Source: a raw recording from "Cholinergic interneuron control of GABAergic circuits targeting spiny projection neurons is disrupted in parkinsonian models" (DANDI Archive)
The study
Cholinergic interneurons release acetylcholine in the striatum, where it acts on GABAergic interneurons that regulate spiny projection neurons. The authors ask how this circuit compares in control and Parkinson's-model mice.

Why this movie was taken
It is one of many repeated trials, made to measure electrically evoked acetylcholine release in both groups. This one is from a Parkinson's-model male C57BL/6 mouse (keyword: dopamine depletion; mouse 1, slice 3, field 1, trial 3), in a live 280 µm sagittal slice. Two-photon imaging (920 nm) shows GRAB-ACh3.0, a membrane sensor that brightens when it binds extracellular acetylcholine. Left: fluorescence, fixed contrast. Right: dF/F against the 3 s before the pulse, black -20% to white +150%, more heavily smoothed. The field is a disc 50 µm across (0.13 µm per displayed pixel); black corners and central dot are unscanned. 240 frames, 0 to 12.28 s, about 0.05 s apart. One electrical pulse is logged at 4.95 s, from a bipolar electrode outside the field. Frames are smoothed over 3 frames, which slightly blurs timing; fine flicker is photon noise; motion and bleaching are uncorrected. The recording was not chosen for its content and may be uneventful. No structures are labelled.

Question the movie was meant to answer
Does sensor fluorescence change around a single electrical pulse in this slice, and if so when, where, by how much and for how long?

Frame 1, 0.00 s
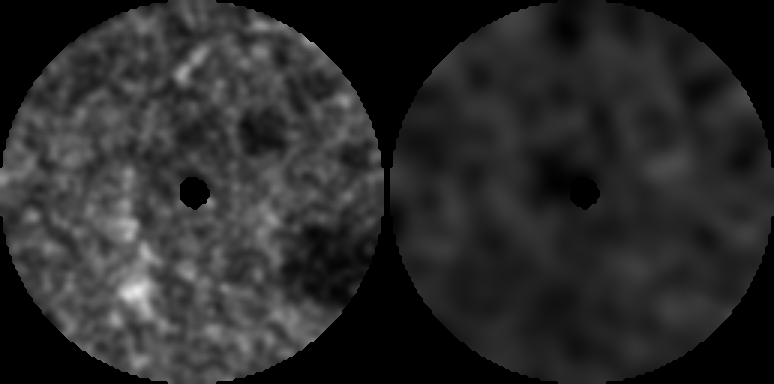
The membrane sensor coats the striatal neuropil in this slice, a dense felt of dendrites and axons in which sparse cholinergic interneurons spread their heavily branched terminals. In other striatal slices, these interneurons often fire spontaneously and release acetylcholine, which muscarinic and nicotinic receptors detect and acetylcholinesterase quickly destroys. GRAB-ACh3.0, built on a muscarinic receptor, brightens when acetylcholine binds, so its signal reflects the balance between release and clearance. Nicotinic receptors let acetylcholine excite some GABAergic interneurons, which in turn inhibit spiny projection neurons. Dopamine normally restrains cholinergic interneurons through D2 receptors, so its loss may alter release. A single pulse at 4.95 s will test how much acetylcholine the local axons can release at once.

For now the tissue is at rest. Sensor-bearing membrane fills most of the field, with a few brighter strands that are probably neurites with more sensor. Two dark gaps, roughly 5 and 12 µm across (the larger cut off by the rim), are probably cell bodies or fibre bundles that carry little sensor membrane; the larger is about the size of a spiny neuron soma. The dF/F averages about +5% across the field, with no patch standing out from this noisy first frame, so no release event is evident. Absolute resting acetylcholine cannot be read from this relative scale.

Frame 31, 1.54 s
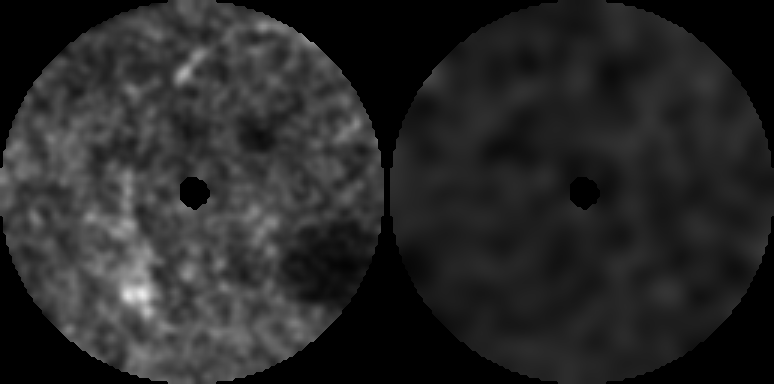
The cholinergic terminals show no detectable synchronous release through the first 1.5 s, but the sensor's fluorescence is sliding slowly. Its dF/F falls from about +6% at 0.3 s to +1 to +2% at 1.54 s, across centre and rim alike. A fall in acetylcholine tone could do this, but gentle bleaching as illumination begins is likelier. The faint patches appear in different places from one moment to the next, as photon noise would, and none persists or spreads. That does not mean the terminals are silent. Cholinergic interneurons in other slices fire a few times per second, but unsynchronised release from scattered axons, cleared quickly by acetylcholinesterase, could average into a steady tone or fall below this noise, and a constant tone would be absorbed into the baseline.

The brighter strands and both dark gaps hold their positions, so the tissue is stable and in focus. The gaps' persistence supports sensor-poor structures, such as cell bodies or fibre bundles, rather than chance dim spots.

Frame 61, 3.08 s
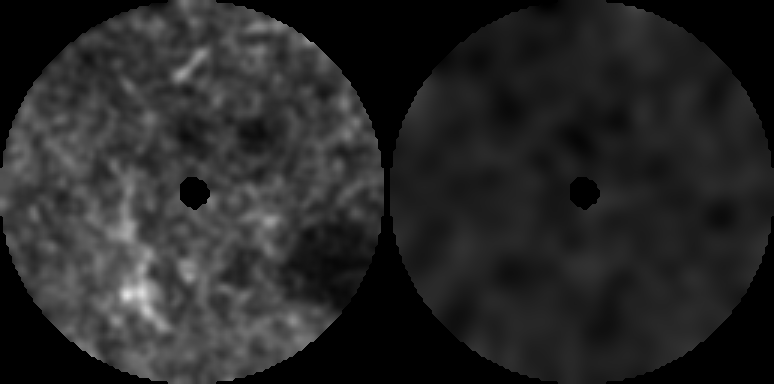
The tissue stays at rest, and the cholinergic terminals show no synchronous release. The sensor's dF/F is near zero across the neuropil. One faint spot reaches about +20% at 2.31 s between the bright strand and the smaller gap, but it is gone a quarter of a second later. It lies in or beside sensor-poor neuropil, where few photons make dF/F noisier, so it is better read as noise than as release from a terminal.

From about 1.95 s the frames belong to the baseline itself, so an average near zero is partly built in. Against that reference the earliest frames sat about 6% higher, and the slide has now slowed to less than 1% per second. The same decline opens other trials of this study, control included, so bleaching or another illumination effect explains it better than falling cholinergic tone in this slice, though a small fall cannot be excluded.

The two gaps and the bright strands persist. Fainter dim patches also recur beside the smaller gap and next to the larger one, so the earlier count of two gaps was too simple; these are probably out-of-focus or smaller sensor-poor structures.

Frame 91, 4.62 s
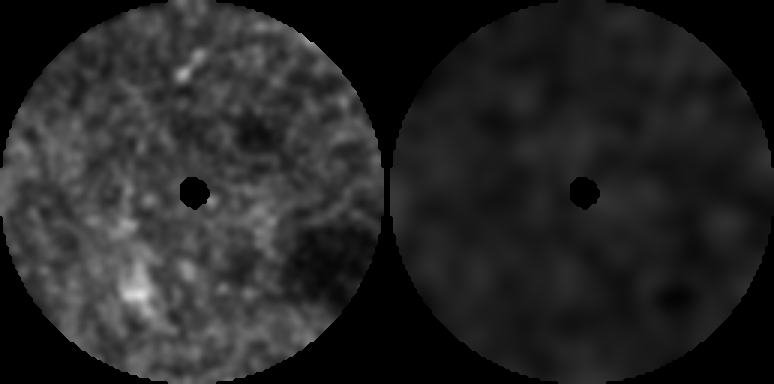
Acetylcholine around these membranes shows no detectable change up to 4.62 s, about a third of a second before the pulse. The sensor's dF/F stays near zero across the neuropil, so no synchronous release by many cholinergic terminals is evident in the sampled frames.

The most tempting candidate is a faint rise at the border of the larger sensor-poor gap at 4.11 s, absent at 4.37 s and back at 4.62 s. A nearby terminal releasing intermittently could do this, but the same spot dipped below baseline at 3.08 s. Flicker in both directions fits photon noise at a dim edge, or slight tissue movement there, better than transmitter release.

The bright strands and both gaps hold their positions, so the slice is steady. A large, widespread rise locked to the pulse would therefore stand out as evoked, although this quiet baseline cannot say how much tonic acetylcholine the dopamine-depleted tissue contains.

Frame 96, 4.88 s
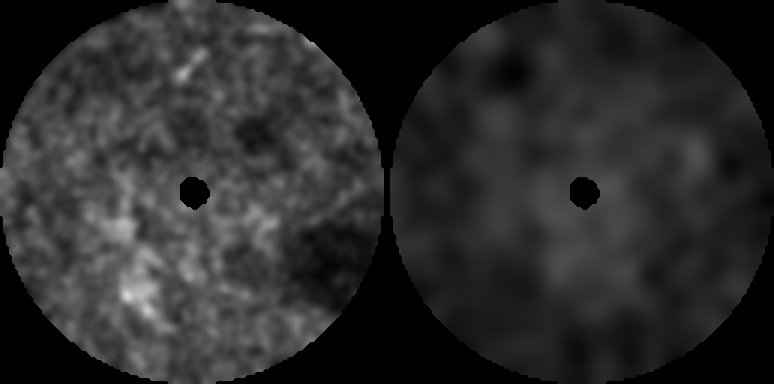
Acetylcholine has probably just begun to rise around these membranes as the stimulus recruits cholinergic axons. The sensor stays at baseline through 4.83 s, then at 4.88 s its dF/F climbs to roughly +15 to +25% across the central neuropil, while the rim stays near zero. This rise is far broader than the earlier isolated flickers, so it suggests release from many sites rather than one terminal.

It appears about 0.07 s before the logged pulse, but the three-frame smoothing lends this frame a quarter of the next one, which should span the pulse, so this is the evoked response leaking backward. Other trials of this study, control included, start rising in this same frame, which argues against a spontaneous event that happened to come early. They also lead at the centre, so the central bias does not mark a release hotspot: if the laser spirals inward, the centre is simply sampled later after the pulse. The strands and gaps have not moved, which argues against tissue movement.

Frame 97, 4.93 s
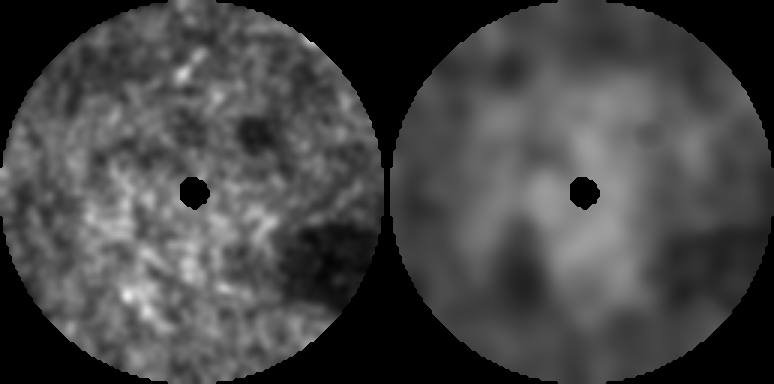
Acetylcholine is now rising steeply across the neuropil, as expected if the pulse fires many cholinergic axons together and their terminals release almost at once. Within one frame the sensor's dF/F climbs from about +15 to +30% to roughly +60 to +80% over the central neuropil, and the rim begins to follow at about +20 to +30%. That spread strengthens the case for evoked release, and the three-frame smoothing, which includes frames at and after the pulse, can explain the slightly early onset. The weaker rim probably reflects scan order rather than fewer terminals.

The response is uneven. The larger gap rises little, fitting a structure with few sensor membranes. More surprisingly, an oval that overlies the brightest strand also stays near +10 to +15%, so the structure that is brightest at rest responds among the least. Some of its fluorescence may come from internal sensor that acetylcholine cannot reach, or from autofluorescence, though local release could also be weaker.

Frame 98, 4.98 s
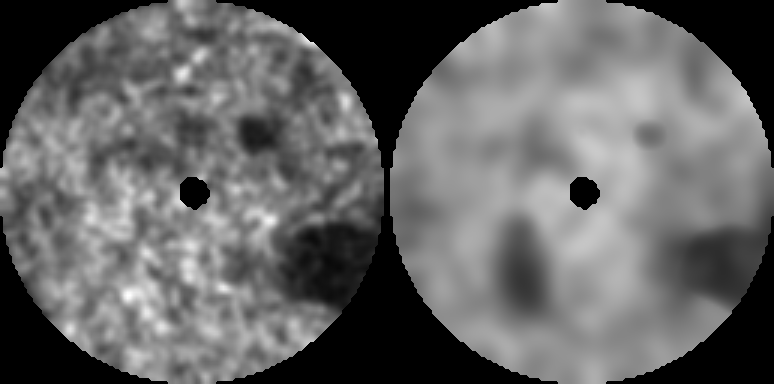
Acetylcholine has now risen across nearly the whole field, as expected if the pulse recruits cholinergic axons together and their many scattered terminals release. In one frame the sensor's dF/F at the rim jumps from about +20 to +30% to roughly +65 to +90%, while the centre gains less, reaching about +90 to +105%. This catch-up makes the earlier central bias look like scan timing and smoothing rather than a release hotspot. Diffusion from the centre would probably be too slow to fill the field in 50 ms, especially against acetylcholinesterase.

The larger gap stays at only about +10 to +25%, while the smaller dips to about +50% at its core, probably lifted by surrounding neuropil. The weak region over the brightest strand now stands out as an oval, about 5 by 12 µm and near +30%, although it is roughly twice as bright as the neuropil at rest. Its defined outline and high resting fluorescence favour a cell body or process with internal sensor or autofluorescence over weaker local release, though its identity is unproven.

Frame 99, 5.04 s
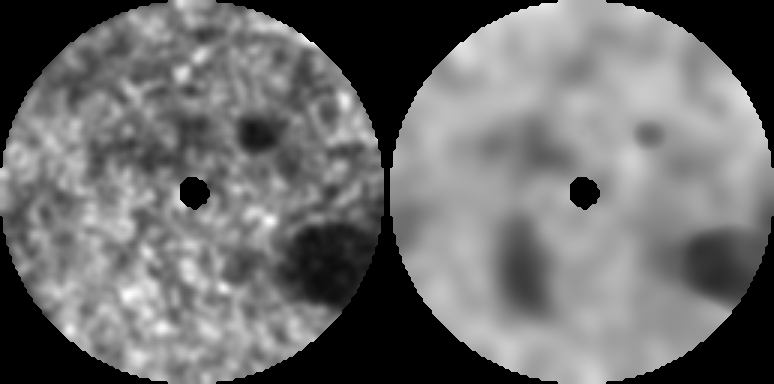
Acetylcholine sensing is reaching its peak about 0.1 s after the pulse. The sensor's dF/F now sits near +85 to +105% across most of the neuropil, with the rim up to about +95 to +115%, while the centre has stopped climbing and may have slipped slightly. With the centre no longer leading, a central release hotspot looks still less likely; many scattered terminals releasing together fits better. Free acetylcholine is probably already falling as acetylcholinesterase breaks it down and diffusion dilutes it, with the sensor's own unbinding delaying the visible decline.

The larger gap and the oval still respond weakly, near +15 to +30% and +25 to +45%. A patch of neuropil beside the centre now stands out too, at about +50 to +65%. It partly overlaps tissue that was dim at rest, so it probably contains less responsive membrane, though photon noise contributes and weaker local release remains possible.

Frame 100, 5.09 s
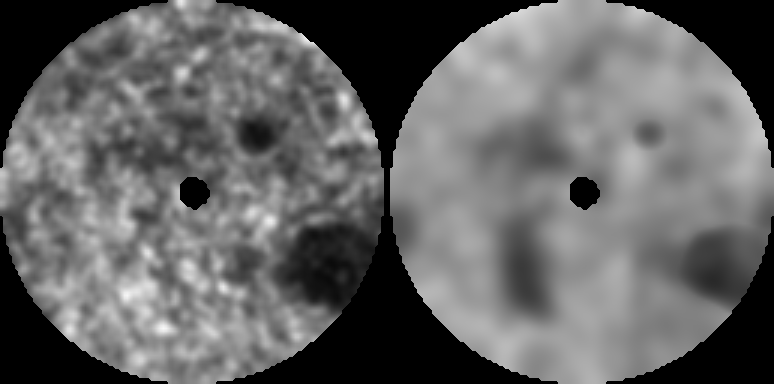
Acetylcholine sensing has passed its peak and begun to fall across the neuropil, about 0.14 s after the pulse. The sensor's dF/F eases from roughly +90 to +105% to about +80 to +90% over most of the field, and the rim, which was still climbing a frame ago, now slips too. A drop this small could be noise at one spot, but it is shared by most of the neuropil and the gaps have not moved, so it probably marks early clearance. Acetylcholinesterase is probably removing free transmitter with little new release to replace it, while the sensor's own unbinding slows the visible decline. Brief nicotinic excitation of interneurons could already be over, though this sensor cannot show that.

The larger gap and the oval remain weak. The less responsive patch beside the centre persists near +35 to +45%, which argues against photon noise alone and favours less responsive membrane or weaker local release.

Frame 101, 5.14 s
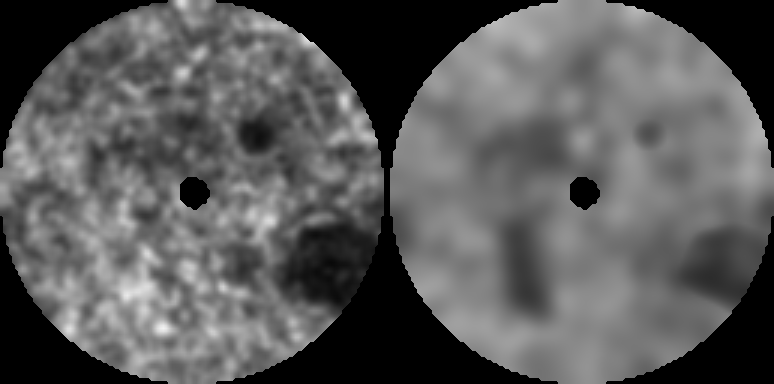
Acetylcholine sensing is now falling clearly, about 0.2 s after the pulse, as clearance outpaces any continuing release. The sensor's dF/F drops from roughly +80 to +90% to about +60 to +75% over most of the neuropil, and the rim falls with it. This second shared drop is larger than the last, so the decline no longer rests on one small step. Before the pulse the fluorescence slid by only about 1% per second or less over several seconds, far too slowly for bleaching to explain a fall this steep.

The fall is broad, without an edge sweeping across the field, which fits acetylcholinesterase acting throughout the neuropil better than transmitter draining from one source. Sensor unbinding probably sets much of the visible pace, so free acetylcholine may be lower than the signal implies.

The oval and larger gap fall only a few points, to about +20 to +25%, having gained little to lose. The weak patch beside the centre persists near +30 to +40%. A small spot next to it stays near +80%, but photon noise could explain that.

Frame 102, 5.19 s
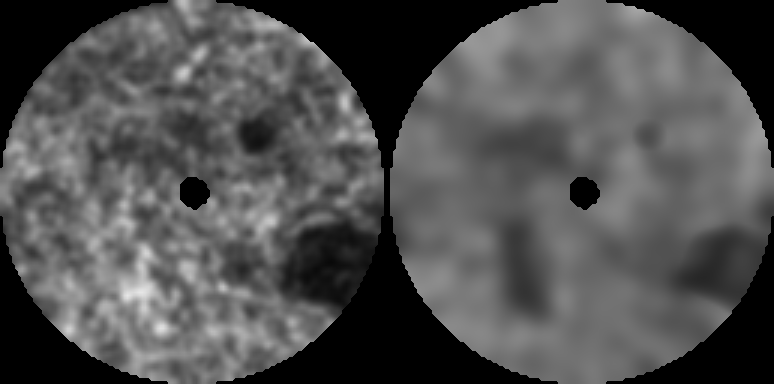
Acetylcholine sensing keeps falling about 0.24 s after the pulse, as expected if clearance outpaces any remaining release. The sensor's dF/F drops from about +60 to +75% to roughly +50 to +60% over most of the neuropil, so about two-fifths of the peak has gone in 0.15 s. The pace is similar to the previous step, with no second rise to suggest another synchronous release. The enzyme has probably removed much of the free transmitter already, leaving sensor unbinding to set much of this pace.

Parts of the rim remain higher, near +65 to +70%. The rim lagged during the rise as well, which fits earlier sampling of the rim within each frame better than slower clearance there.

The small spot beside the weak patch has dropped to about +55%, so it was not a lasting release site. The weak patch itself persists near +25 to +30%, its outline slightly altered, probably by noise. The oval and larger gap remain lowest.

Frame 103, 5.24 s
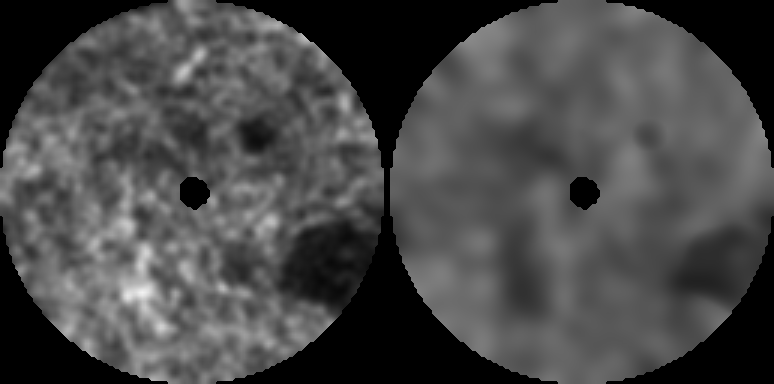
Acetylcholine sensing continues to fall about 0.29 s after the pulse, and roughly half the peak has now gone within about 0.2 s. The sensor's dF/F drops from about +50 to +60% to +40 to +50% over most of the neuropil. This step looks somewhat smaller than the two before it, as expected if bound sensor is emptying roughly exponentially, though one step cannot prove slowing. Free acetylcholine may already be close to its resting level, with the sensor's own unbinding making the transmitter appear to linger.

The oval and larger gap stay lowest, near +15 to +20%, and their contrast with the neuropil is shrinking because the surrounding signal has more to lose. The weak patch beside the centre remains near +20 to +25%, but its far end has merged into its surroundings. Its exact outline is therefore partly noise, and it is less secure as a distinct structure than the oval. A few small spots near +55% are no stronger than the flicker between frames, so they do not indicate renewed release.

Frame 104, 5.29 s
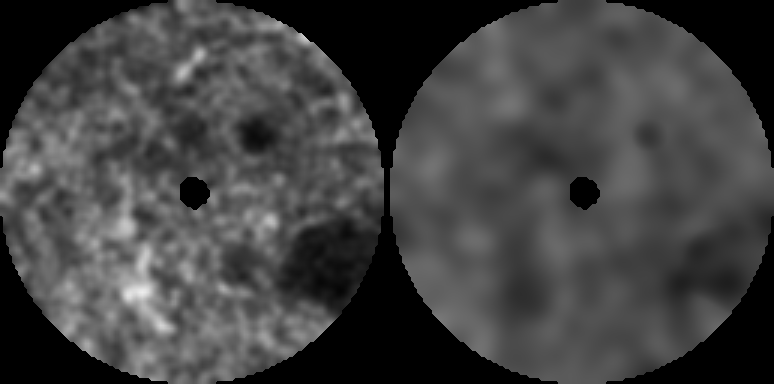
Acetylcholine sensing keeps declining about 0.34 s after the pulse, and roughly two-thirds of the peak has now gone. The sensor's dF/F falls from about +40 to +50% to +30 to +40% over most of the neuropil. Each recent frame has lost roughly a fifth of the remaining signal, so the shrinking steps now better support a near-exponential decay, with a time constant of about a quarter of a second. That pace alone cannot separate sensor unbinding from slow removal of transmitter, though acetylcholinesterase makes unbinding the likelier limit. No shared upturn interrupts the fall, so this frame shows no second synchronous release.

The larger gap is lowest, near +5 to +10%, while the oval, the smaller gap and the weak patch sit near +15 to +20%. The oval's outline is blurring as the surrounding signal falls toward its level, as expected if it holds less responsive fluorescence. Brighter spots in the neuropil match ordinary flicker and do not mark terminals.

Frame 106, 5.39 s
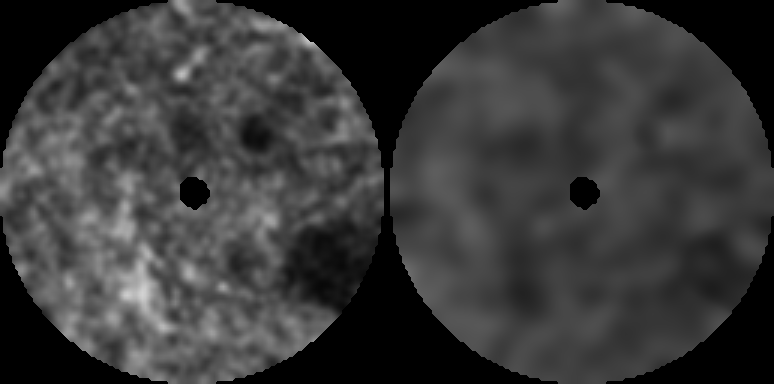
Acetylcholine sensing keeps falling about 0.44 s after the pulse, with roughly three-quarters of the peak now gone. Over two frames the sensor's dF/F drops from about +30 to +40% to +18 to +27% across most of the neuropil, close to what the quarter-second time constant inferred earlier predicts. For the neuropil as a whole there is still no sign of a slower second phase. The signal remains above its pre-pulse level, but much of that remainder is probably acetylcholine still bound to sensor rather than free.

One stretch near the rim, on the side away from the larger gap, is falling behind the rest. It averages about +30% and reaches about +40%, a wider and stronger excess than any flicker before the pulse, so transmitter there may be clearing more slowly or still being released. Elsewhere the pattern set by the pulse is fading: the oval and larger gap remain lowest, near +5 to +15%, while the smaller gap is now hard to separate from its surroundings.

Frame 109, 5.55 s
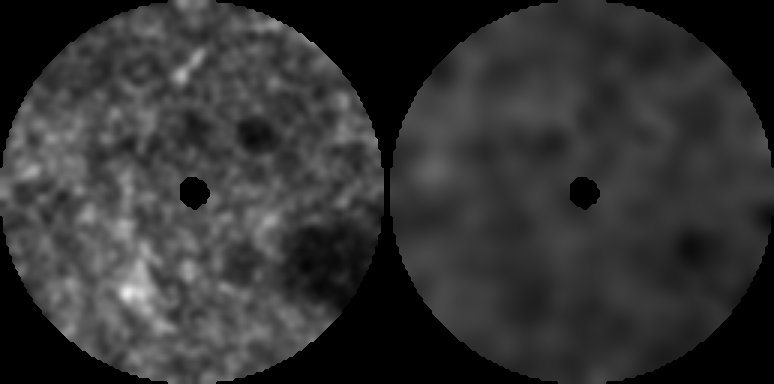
Acetylcholine sensing stops falling as fast about 0.6 s after the pulse, with more than four-fifths of the peak gone. The sensor's dF/F has eased from about +18 to +27% to roughly +11 to +20% over most of the neuropil, but the last step is almost flat: the neuropil holds near +15 to +16%, where a quarter-second time constant predicts about +12%. A slower phase is emerging, which could reflect delayed sensor unbinding, slowly clearing transmitter or fresh release.

Fresh release is likeliest near the rim, on the side away from the larger gap. Neuropil there stopped falling near +25% and has crept up to about +27%, with a core near +45%, while its surroundings fell. That excess is far above the pre-pulse flicker, and unbinding alone cannot make a signal climb. Terminals there are probably releasing again. In other slices a cholinergic interneuron that fires one evoked spike waits about 0.6 s before the next (PMC12187130), so axons resuming their own firing is one possible source.

The larger gap and oval remain low, near 0 to +10%. The weak patch beside the centre is no longer clearly separate from its surroundings.

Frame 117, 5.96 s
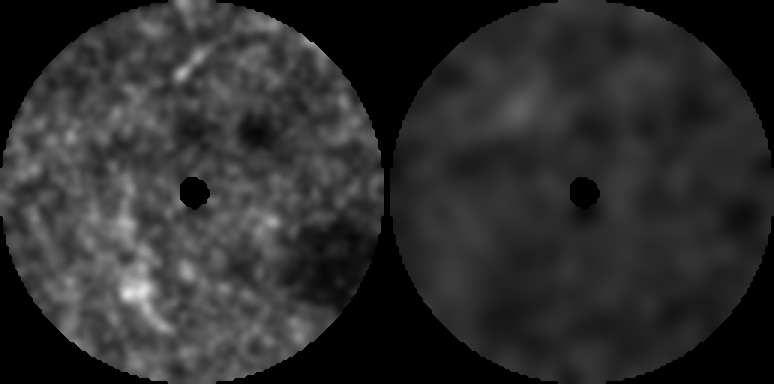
Acetylcholine sensing lingers through the second half-second after the pulse, because the fast decay gives way to a slower phase and some places brighten again. The sensor's dF/F hangs near +13 to +16% until about 5.81 s and only then eases to about +5 to +13% at 5.96 s; a quarter-second time constant predicts about +2%. The slow phase also appears in neuropil away from the brightest patches, so sensor unbinding or slow clearance probably contributes. Baseline drift runs downward and cannot explain it.

Local release probably adds to it. Neuropil near the rim climbs to about +34% at 5.65 s and stays above +30% to 5.81 s before dropping to about +10% by 5.96 s. A second patch, toward the thin upper strand, rises from about +24% to +33% at 5.75 s and still holds near +30% now. Both exceed any pre-pulse flicker, last several frames and occur while the field falls, which fits a few axons or clusters of terminals releasing out of step rather than a second synchronous volley. The tissue does not move, so an edge artefact is unlikely. The larger gap and oval now largely merge with their surroundings in dF/F, as expected once the evoked signal fades.

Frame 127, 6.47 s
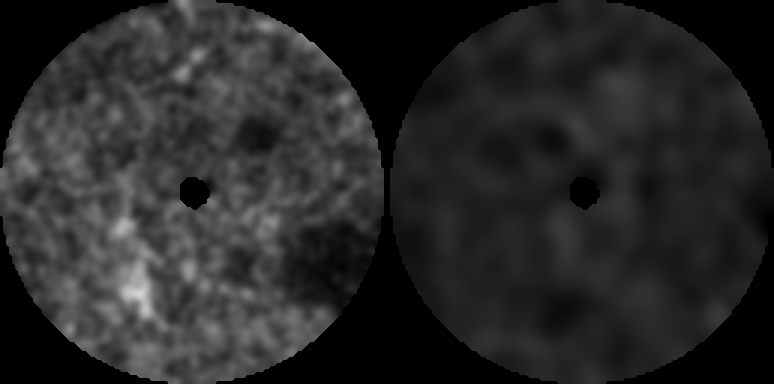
Acetylcholine rises locally once more before the field settles close to rest about 1.5 s after the pulse. Neuropil between the thin upper strand and the rim falls to about +12% at 5.91 s, then doubles to about +25% at 6.06 and 6.11 s as a band roughly 20 µm long, and fades by 6.22 s. A second area between the centre and the smaller gap brightens to about +20% in the same frames. Both exceed the pre-pulse flicker, and a signal that falls and rises again cannot be slow sensor unbinding. The band's shape suits release along part of an axonal arbor, though no axon is labelled. Such scattered release probably comes from axons firing out of step after the volley, or from delayed release at their terminals.

Over most of the neuropil the sensor's dF/F eases from about +5 to +13% to roughly 0 to +6%, with no second synchronous release. A few percent still remain above the level just before the pulse. A faint arc around the smaller gap at 6.32 to 6.37 s barely exceeds noise. The strands and both gaps persist, so loss of focus does not explain the return.

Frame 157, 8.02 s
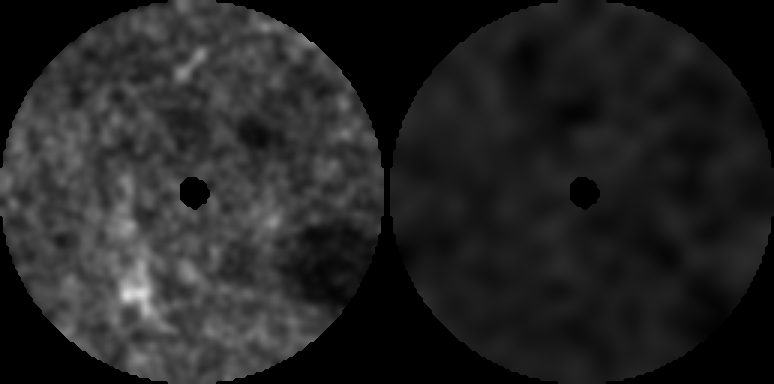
Acetylcholine sensing finishes its slow return during this interval, and the tissue shows no second synchronous release. The sensor's dF/F holds near +2 to +3% until about 6.9 s, passes zero at about 7.1 s and reaches roughly -6 to -1% across most of the neuropil by 8.02 s. The first part is probably the end of the slow tail. The dip below zero continues the gradual slide seen before the pulse, so bleaching or drift is its likeliest cause, rather than a fall in cholinergic tone.

Weak patches near the centre, between about 6.6 and 7.1 s, only just exceed the flicker seen at rest; a little further local release is possible there but not secure. After that, faint patches appear in new places without persisting. The bright strands and both gaps hold position, which argues against a loss of focus. The pulse therefore left no detectable lasting rise in acetylcholine here, although absolute tone remains unknown.

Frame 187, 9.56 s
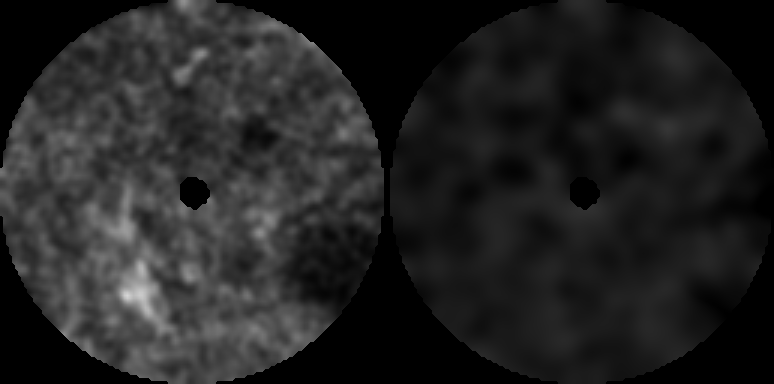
Acetylcholine sensing stays just below its pre-pulse level through 4.6 s after the pulse, and the cholinergic terminals show no further synchronous release in the sampled frames. The sensor's dF/F remains near -8 to +2% over most of the neuropil, with darker and lighter patches that move from frame to frame. A faint band near the smaller gap at 9.30 s has changed shape by 9.56 s, so it is no stronger a candidate for local release than the flicker before the pulse.

The slight dip has not recovered. A post-stimulus pause in cholinergic firing would be a poor explanation, since pauses in other striatal work usually last well under a second; any such pause would probably have been hidden beneath the sensor's own decay. Gradual bleaching or drift is likelier, because the fluorescence was already sliding before the pulse, although a small, lasting fall in tone cannot be excluded. The strands and both gaps hold position, so the tissue remains in focus.

